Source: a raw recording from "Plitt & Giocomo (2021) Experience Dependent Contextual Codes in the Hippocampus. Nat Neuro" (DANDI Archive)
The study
The authors image hippocampal CA1 neurons through an implanted cannula while head-fixed mice run virtual linear tracks whose appearance is blended between two extremes (morph 0 and 1). Groups differ in which blends they saw in training; the study asks how prior experience shapes the coding of position and context.

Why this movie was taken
It is one session excerpt of many, not chosen for its content. Awake male wild-type mouse R6 is in the rare morph group, trained largely on the extremes. Neurons in the pyramidal layer express jGCaMP7f (AAV1-syn), brighter as calcium rises with firing. Left: two-photon fluorescence. Right: same field, rise above each pixel's clip median divided by local noise; bright spots are active cells, fine speckle is noise. The clip has 140 frames over 44.95 s, about 0.32 s apart; each averages 5 raw frames, then is aligned and smoothed over neighbours, so fast events blur. Scale not recorded. Lap 18 (morph 0.5) 2.8-23.9 s; lap 19 (morph 1) from 30.6 s to past the end; rewards 15.4 s (339 cm) and 42.2 s (323 cm); licking 14.4-16.6 and 42.2-43.5 s. The mouse is nearly still about 16-20 s and at the end.

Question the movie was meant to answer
Which cells become active, when and where in the field, and does activity vary with track position, running, reward or track appearance?

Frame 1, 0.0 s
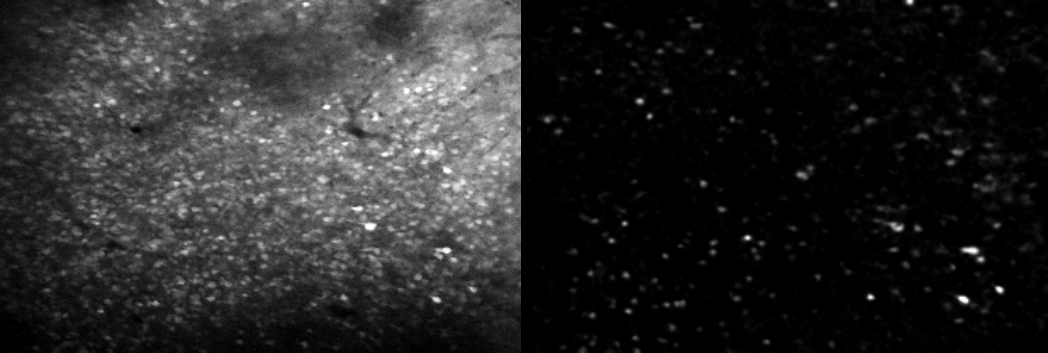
This is a sheet of CA1 pyramidal neurons in an awake mouse, their somata packed tightly around blood vessels that show as unlabelled shadows, including a branching one. Synapsin-driven jGCaMP7f may also label some interneurons. Resting brightness mixes indicator expression with calcium, so the map of rise above each pixel's median is the better guide to who has been firing.

In other work, CA1 cells combine input from CA3 and entorhinal cortex, and many fire only within a place field, often in one context. At any position only a small subset is active, and neighbouring cells commonly prefer different places. The experiment asks whether these subsets switch, blend or persist when the track is morphed, here from 0.5 on lap 18 to 1 on lap 19, in a mouse trained mainly on the extremes.

Lap 18 has not yet begun, and the network is already sparsely active. About 30 compact profiles stand clearly above baseline, scattered across the field; the four or five brightest are somata loosely grouped on the far side of the branching vessel, while most of their densely packed neighbours stay near baseline. Some may be carrying calcium from spikes fired earlier, since the indicator decays more slowly than spiking. One frame cannot show whether they are tied to position, the between-lap period or spontaneous bursts.

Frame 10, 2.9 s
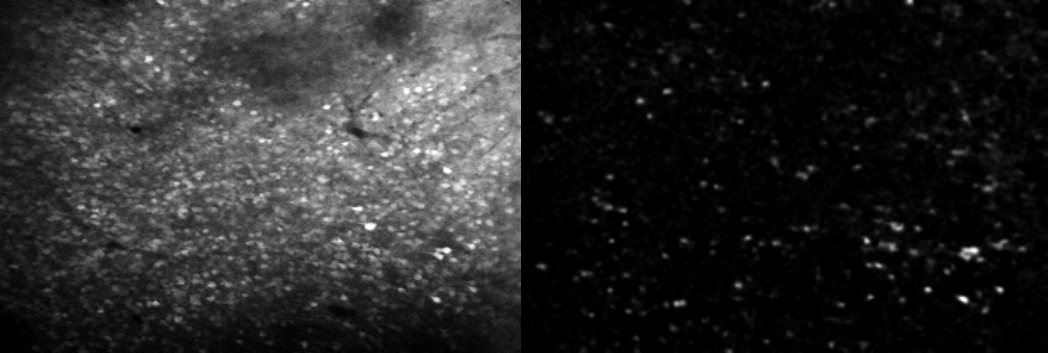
The active subset of CA1 neurons is turning over gradually rather than switching all at once. On the far side of the branching vessel, several somata rise from about 1.3-1.9 s and are clearer by 2.6-2.9 s, including one beside the brightest pair, while another soma in the same group and one nearer mid-field fade. Most of their neighbours stay near baseline, so this is selective recruitment rather than a field-wide surge.

The recruitment starts before lap 18 begins at 2.8 s, so entering the morph 0.5 track cannot have triggered it; between-lap running or spontaneous bursting are possible drivers. Place fields at the start of the track would need to show themselves later.

The brightest pair and a soma below it stay high throughout. With a fast indicator, nearly 3 s of elevation makes repeated firing more likely than leftover calcium alone, although temporal smoothing and slow calcium clearance after a strong burst could also prolong it.

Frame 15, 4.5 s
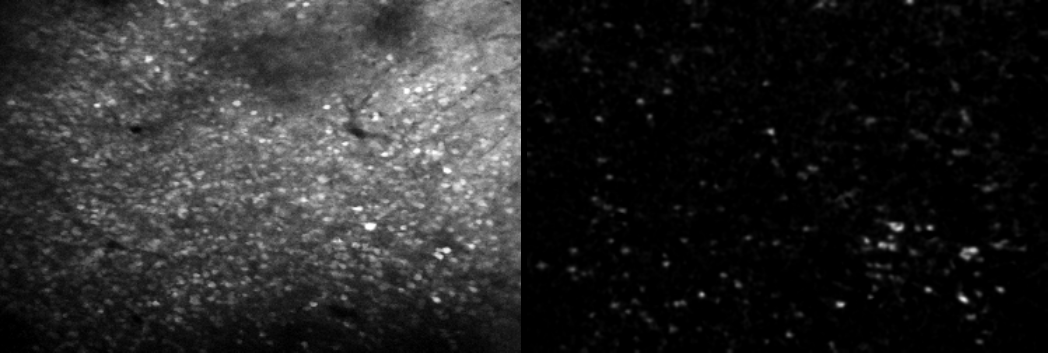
The CA1 subset keeps turning over as the mouse starts lap 18, but more cells fall quiet than join: clearly active profiles drop from about 37 at lap entry to 26 by 4.5 s, although running quickens. A few recruits do follow entry onto the morph 0.5 track. On the far side of the branching vessel, a small soma near a curved, persistently active cell emerges around 3.9 s and strengthens through 4.5 s. Two more somata, one nearer mid-field and one below the active group, become distinct at about 4.2-4.5 s. Their scatter and slightly different onsets, against a falling total, argue against a shared, field-wide start-of-lap response.

These late risers are candidates for cells tuned to the early track, but running or spontaneous firing could also recruit them, and one pass cannot separate these.

The long-active brightest pair weakens gradually from about 3.6 s, as do several small neighbours. Firing has probably slowed or stopped there, leaving calcium to be pumped out and the indicator to unbind. The curved cell stays active across lap entry, so its activity is not confined to the track.

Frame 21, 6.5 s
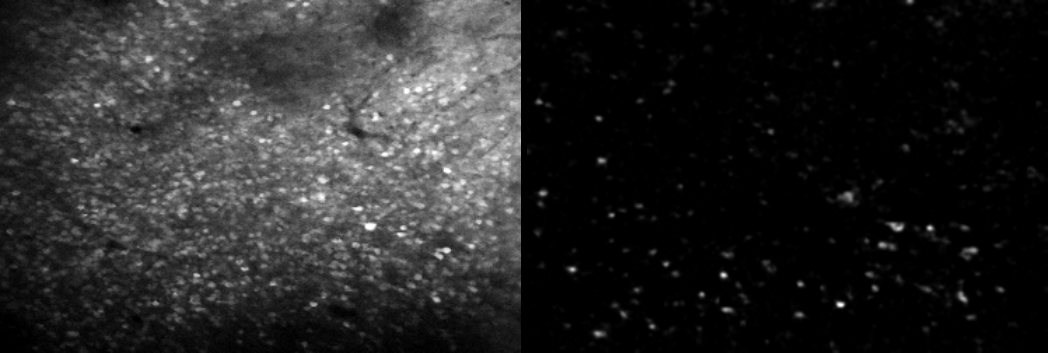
Early in lap 18, CA1 activity is spreading out: the cells that were active before the lap wane while new ones are recruited across the pyramidal layer. The long-active pair and the soma below it keep dimming, as expected if their firing has slowed. Meanwhile the soma below the group that became distinct at lap entry strengthens to become one of the strongest by 6.5 s, and scattered cells on the opposite side of the field rise, mostly from about 5.2-5.8 s. This staggered handover fits cells tuned to successive track positions, but running or slow spontaneous fluctuations could also produce it.

Between the branching vessel and the curved cell, an irregular patch wider than one soma builds steadily from about 4.9 s. It is probably a larger neuron with its proximal processes, perhaps an interneuron, or several overlapping cells; its shape alone cannot decide.

The curved cell and its small neighbour stay elevated, so the turnover is only partial.

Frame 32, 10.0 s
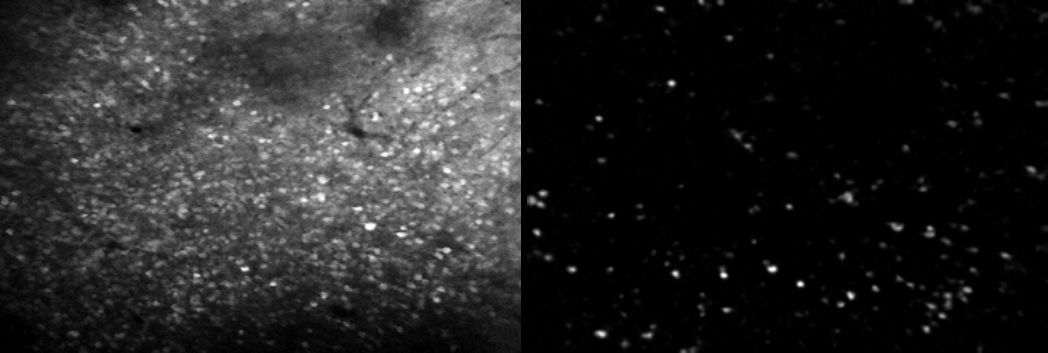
CA1 widens its active set as lap 18 continues and the mouse slows: clearly active profiles grow from about 25 at 6.5 s to 39 at 10.0 s, so recruitment outpaces loss. Local handovers still occur. The clearest is between two neighbouring somata below the active group: the one that dominated at 6.5 s declines steadily, while the cell beside it rises from about 7.4-7.8 s, matches it at 8.4 s and is the brighter from 8.7 s. Towards mid-field, one soma strengthens by 7.1-7.8 s and a second by 7.8-8.4 s; a third, farther across, follows around 8.7 s. All three remain high at 10.0 s. Such staggered onsets, even between adjacent cells, fit neighbours tuned to different track positions, though one pass cannot exclude a drifting, non-spatial sequence.

The irregular patch holds a near-plateau and the curved cell fades only slightly. Activity this prolonged during the lap suggests broad tuning or tonic firing, and modestly favours an interneuron for the patch.

Around mid-field, a faint, elongated signal emerges from about 7.8 s and strengthens; it is probably a neurite or an obliquely sectioned cell.

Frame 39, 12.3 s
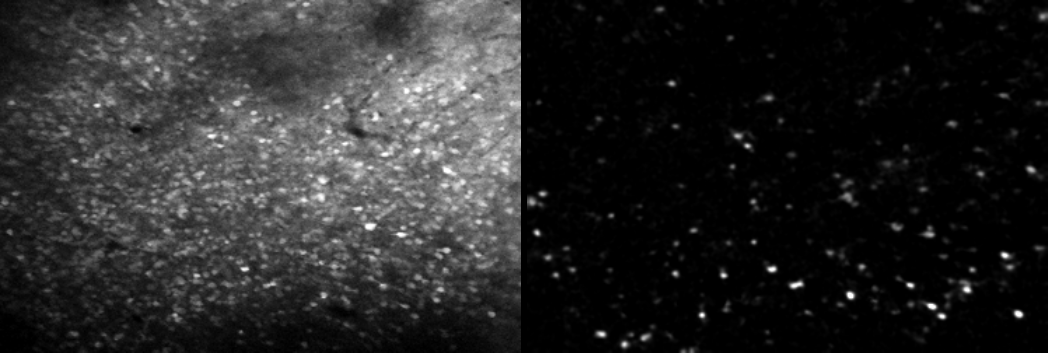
CA1 goes on enlarging its active set as the mouse slows towards the reward zone, reaching about 54 clearly active profiles at 11.3 s before levelling near 49. The new cells are most conspicuous beyond the curved cell on the side away from the branching vessel. There, one soma already active at 10.0 s brightens to a plateau by about 11.6 s, two others in the lower cluster climb from about 10.3-10.7 s, and a nearly silent cell farther out emerges at about 10.7 s and is among the strongest by 12.3 s. Towards mid-field, a soma active at 10.0 s is joined by an adjoining one by 11.6 s, while several on the opposite side of the field dim.

These rises precede both licking (14.4 s) and reward (15.4 s), so consumption cannot drive them. Tuning to later track positions fits, but reward anticipation, slowing or spontaneous drift remain possible.

The irregular patch and curved cell now weaken, which makes tonic firing less likely and modestly weakens the interneuron reading of the patch. The elongated mid-field signal strengthens.

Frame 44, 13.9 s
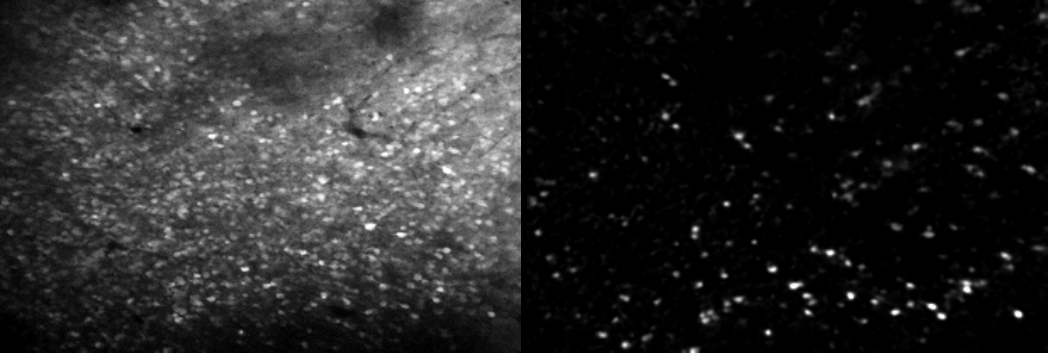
CA1 now recruits more cells faster than at any point since lap entry, as the mouse nears the reward zone: clearly active profiles rise from about 48 at 12.9 s to 72 at 13.9 s. In the lower active band, on the side away from the branching vessel, a weakly active soma brightens from about 12.9 s and is strong by 13.6 s. Cells flanking it follow at about 13.3 s. Small somata beside the persistently bright elongated pair, and a tight cluster farther along the band, rise over the same second, as do scattered cells across the layer by 13.6-13.9 s.

These onsets fall within about a second but affect only selected cells, while others fade at the far edge of the field. This makes a uniform rise in excitability unlikely. In other work, CA1 fields can crowd near reward, though reports differ (PMC12229899), so tuning to this stretch or reward anticipation fits. Slowing on approach could contribute. Most rises begin by 13.3-13.6 s, before licking at 14.4 s.

The elongated pair and several earlier recruits stay high, so new activity overlaps the old rather than replacing it.

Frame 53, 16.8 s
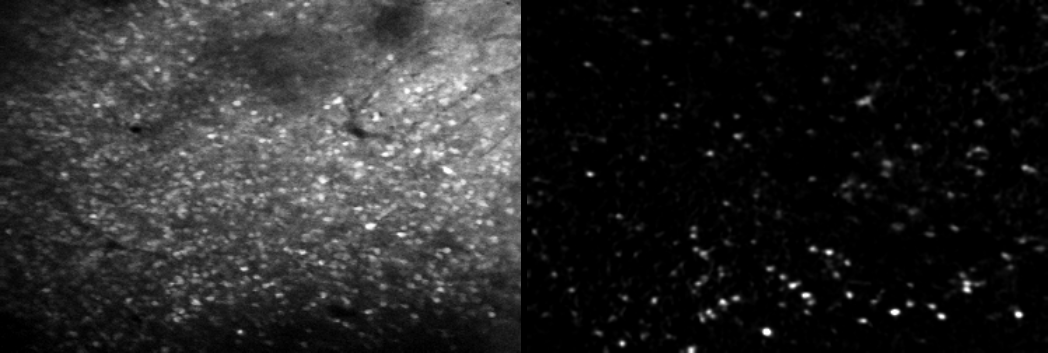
CA1 stops adding cells in bulk as the mouse licks, collects reward and comes to rest, and the cohort recruited on approach largely winds down. Many of its members dim from about 14.9-15.5 s, including scattered somata across the upper field and several in the lower active band, and the loss is clearer by 16.8 s. Place-field exit, reduced drive as running slows, or both could explain it; the gradual fall fits calcium clearance after firing drops.

A few cells depart from this. A soma at the outer edge of the lower band climbs sharply by 14.9 s and remains among the strongest at 16.8 s. It rises before reward at 15.4 s, so delivery cannot have started it; licking, anticipation or position could. Another, towards mid-field, emerges by 15.5 s and strengthens, making it a weak candidate for reward- or rest-related firing.

No field-wide surge follows reward. Thread-like texture at 16.8 s may reflect tissue movement, so small changes there are uncertain.

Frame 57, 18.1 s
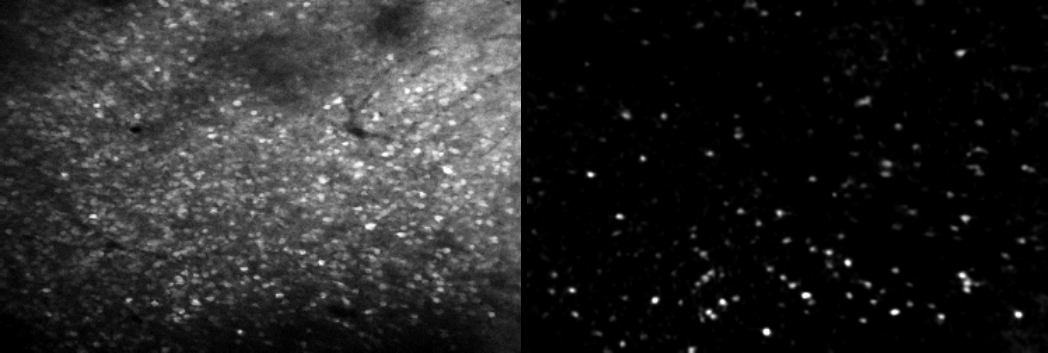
CA1 keeps recruiting cells while the mouse is nearly still, so this turnover is unlikely to come from crossing place fields; clearly active profiles climb from about 46 at 17.1 s to 55 at 18.1 s. Across the field from the branching vessel, one soma in the lower band is clearer by 17.1-17.5 s and strong by 18.1 s, while a second, nearer mid-field, strengthens from about 17.5 s. On the vessel side, a soma in the lower band brightens from about 17.5 s, and an almost silent cell above a tight trio appears at 17.5 s and is distinct by 18.1 s. Neighbours in the same band dim, including one of the strongest, fitting calcium clearance after reduced firing.

In other work, immobility brings sharp-wave ripples, and CA1 place cells can go on encoding location while the animal is still (PMC13400744). Either could contribute, but these staggered, roughly second-long rises do not look like one shared ripple, though smoothing hides brief events. A delayed reward response is also possible.

The outer-edge soma that rose before reward stays bright after licking ends at 16.6 s, so its elevated calcium outlasts licking. From about 16.5 s the tissue warps slightly as the mouse settles, but by less than a fifth of a soma width, too little to create compact new somata.

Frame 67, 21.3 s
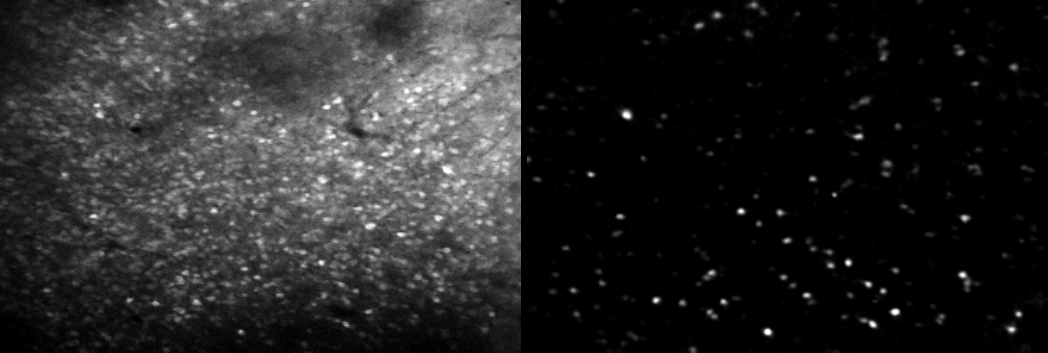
CA1 recruitment peaks during the pause and then almost stops as the mouse moves off again. Clearly active profiles climb to about 61 at 19.4 s and fall to 45 by 21.3 s, with hardly any new cells after 20.0 s, as if rest-related firing ends and calcium clears. The clearest recruit lies near the small round vessel: already rising at 18.1 s, it is strong by 18.8-19.1 s and still high at 21.3 s. At mid-field, three neighbouring somata diverge: one strengthens to a plateau by about 19.7 s, the second peaks around 18.8-19.1 s and partly dims, and the third peaks near 19.4-19.7 s and fades.

These rises begin while the mouse is nearly still and almost 3 s or more after reward, so new position or running cannot easily explain them, and a direct reward response becomes less likely. Rest-related firing or slow internal drift fits better, although a signal lasting over 2 s cannot come from one ripple.

One lower-band soma on the branching-vessel side, nearly silent before, climbs steeply from about 20.4-20.7 s, and another, already bright, strengthens further. They are candidates for renewed running or late-track tuning. The outer-edge soma remains bright.

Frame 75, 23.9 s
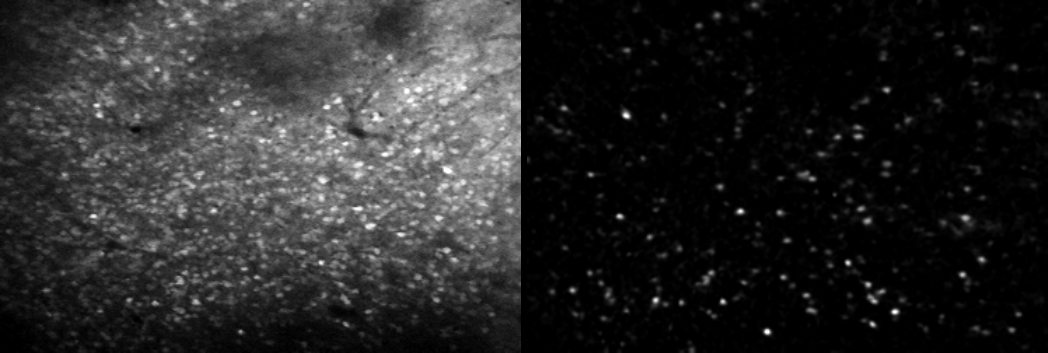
CA1 goes through a lull in recruitment and then brings in a new scattered subset as lap 18 ends. Clearly active profiles fall from about 45 to 35 by 23.3 s, and the cells carried over from the pause mostly dim, including the soma near the small round vessel and several in the lower band. This gradual decline fits calcium clearance after firing falls. The outer-edge soma weakens only partly, so its activity extends well into renewed running.

On the far side of mid-field from the small round vessel, a pair of close somata becomes visible by 23.6 s and strengthens by 23.9 s. A cell beside a persistently active soma near the branching vessel rises by 23.6 s, and small cells in the lower band follow by 23.9 s, when the total is back to about 47.

Recruitment thus begins several seconds after reward and just before the lap ends, favouring late-track position or running over consumption or lap exit, although spontaneous drift remains possible. Fainter speckle also increases from 22.3 s, perhaps from movement, so only compact, persistent rises count as recruitment.

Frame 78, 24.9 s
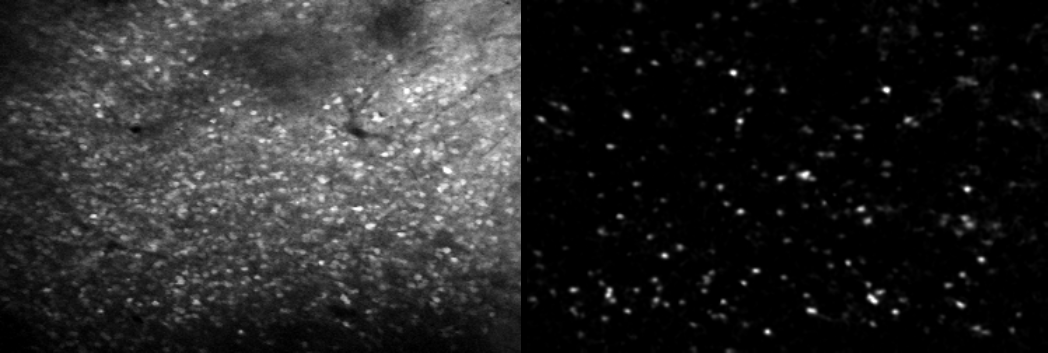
CA1 steps up its selective recruitment as the animal leaves the morph 0.5 track. Beside the branching vessel, one soma brightens by 24.3 s, while another between it and mid-field builds to a plateau by 24.6 s. Farther across, a faint cell becomes strong by 24.6 s. Separate somata above the small round vessel and towards mid-field also rise by 24.3-24.6 s, and two more below mid-field strengthen by 24.9 s.

In the lower band, an elongated soma or touching pair already visible at 23.9 s brightens further, so part of this wave began before lap exit. The later recruits could respond to loss of track cues or code the between-lap period, but ongoing running or spontaneous drift could also drive them.

Meanwhile, the outer-edge soma and a bright lower-band neighbour of the elongated pair dim, consistent with reduced firing and calcium clearance. With many neighbours near baseline, this remains a partial turnover, not a field-wide response to the lap ending.

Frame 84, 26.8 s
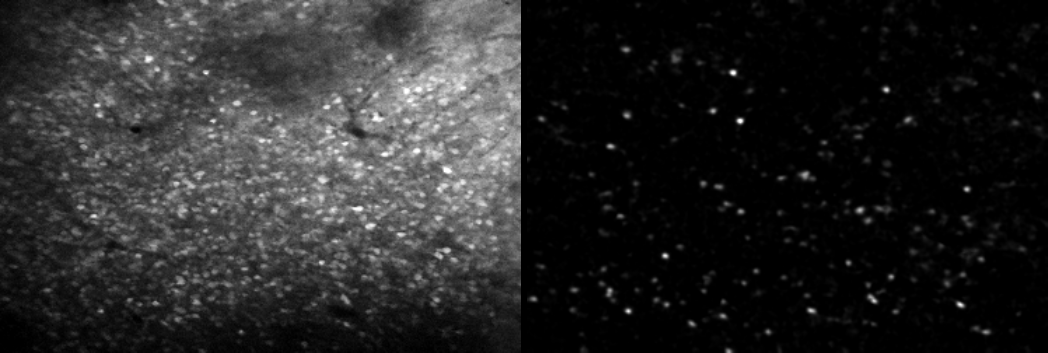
CA1 lets most of the lap-exit wave subside during the between-lap interval, while a few cells persist or join. Beside the branching vessel, the early riser dims modestly. The plateau cell between it and mid-field fades steadily from about 25.5 s, as do the elongated soma or touching pair in the lower band and several small neighbours. This graded loss over 1-2 s fits calcium clearance after firing slows, and it argues against most of the wave representing the whole between-lap period, although a brief response to lap exit remains possible.

Between the small round and branching vessels, one soma brightens and stays strong, and a neighbour emerges by 25.5-25.9 s and persists. In the lower band, a small soma above the fading pair emerges by 25.5 s, while on the small-round-vessel side another remains bright. These later recruits appear over 1.5 s after lap exit and well before lap 19, so neither track position nor morph 1 cues can explain them. Running or internal drift could.

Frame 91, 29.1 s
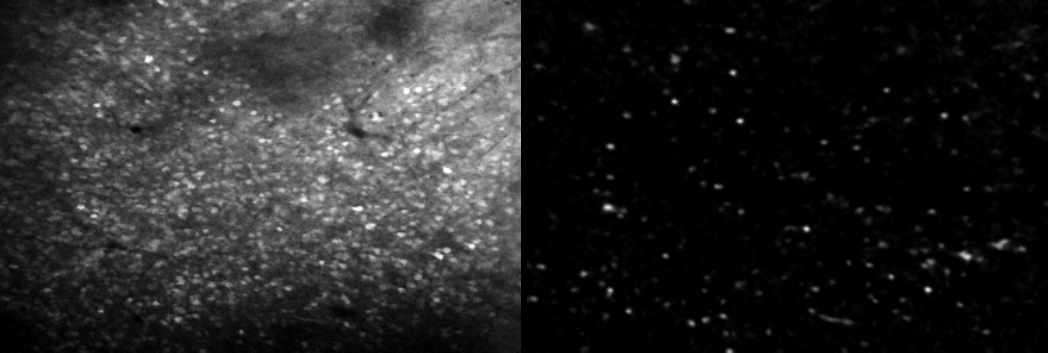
CA1 brings back part of the ensemble that preceded lap 18. In the lower band, on the branching-vessel side, the soma touching the pair that was brightest at the start fills in from a faint ring at about 27.2 s and is strong by 28.5 s. Towards the field's edge, faint streaks sharpen into an elongated body with tapered ends by 29.1 s. Compact somata rise too: one below the small round vessel from about 26.8 s, and two others, near mid-field and lower in the band, by 28.5-29.1 s. All five also brightened around 0.6-2.9 s, and all were silent through the latter half of lap 18.

Because the same cells return shortly before the next lap, aimless drift is a poor explanation for them. Both intervals share fast running, the between-lap scene and an impending track start; morph 1 cues have not yet appeared. In other work, CA1 cells tied to track position are densest near track ends (PMC12229899).

The first soma is compact in raw fluorescence, so it need not be an interneuron. A thin, curved neurite-like process farther down also strengthens, probably belonging to an obliquely cut cell. Meanwhile the touching pair and other lap-exit cells dim, as expected from calcium clearance, and clearly active profiles fall to about 31 after a brief rise to 49 at 27.8 s.

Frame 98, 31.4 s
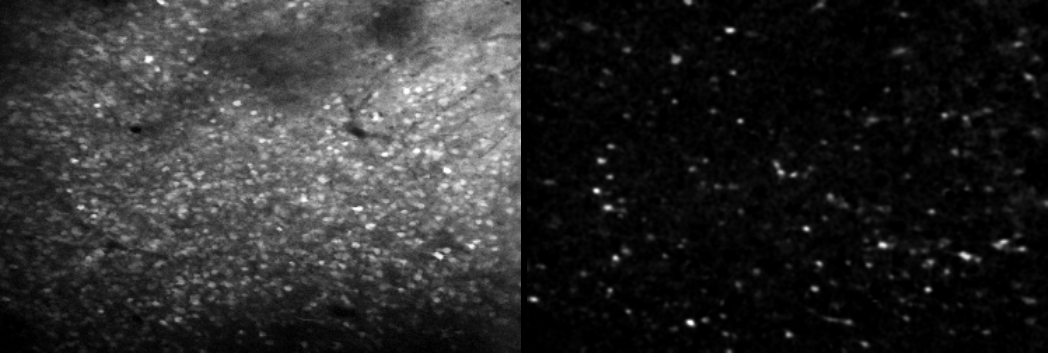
CA1 completes a partial return of its lap-entry ensemble around the start of lap 19. Beyond the small round vessel, towards the field's edge, one soma emerges by 29.8 s and is strong by 30.4 s, when a neighbour and a cell farther down are also clear. Between the two vessels, an angular cluster, probably touching somata or a cell with a short process, builds from about 29.4-29.8 s. In the lower band, a soma on the branching-vessel side strengthens over the same period; it had also been bright in the first seconds of lap 18.

All start before lap entry at 30.6 s, so morph 1 cues cannot have started them; running, the between-lap scene or anticipation of the track could. Several earlier recruits dim, consistent with calcium clearance. The recurring soma beside the former brightest pair and its elongated neighbour stay high across entry, so their activity is not confined to the between-lap period.

After entry, a soma low in the field rises to clear brightness by 31.4 s, about 0.8 s into the lap, the same delay as on lap 18. It is the first candidate for early-track tuning shared by both morphs. Speckle also rises then, probably noise or movement, so fainter changes are uncertain.

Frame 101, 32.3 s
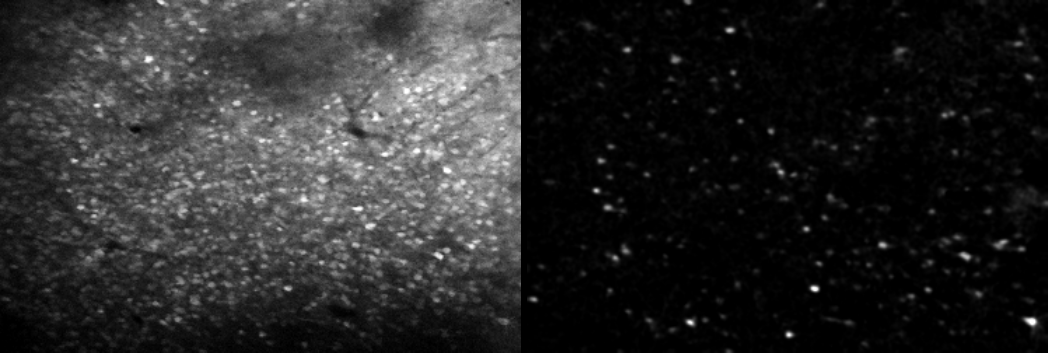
CA1 mixes shared and new cells early in lap 19. Far below the elongated body, at the field's edge, a nearly silent cell appears by 31.7 s and is among the brightest by 32.3 s. In the lower band, below mid-field, an already visible soma climbs steadily to become comparably bright. Both were at or near baseline over the first stretch of lap 18, so they could reflect the change of track, though one lap per morph cannot exclude drift. Their steep rises suggest bursts or rapid spike trains about 1 s after lap entry.

Two other cells repeat. The soma farther down that rose just after entry strengthens further, and near the angular cluster a faint soma emerges by 32.0 s; on lap 18 each rose at a similar delay and distance into the track. They are the better candidates for early-track position irrespective of morph, although running from the same start point could also drive them.

The recurring soma, elongated body and angular cluster dim modestly, fitting reduced firing and calcium clearance. A diffuse glow wider than a soma near the field's edge is probably neuropil or an out-of-focus cell, although a focal shift could mimic it.

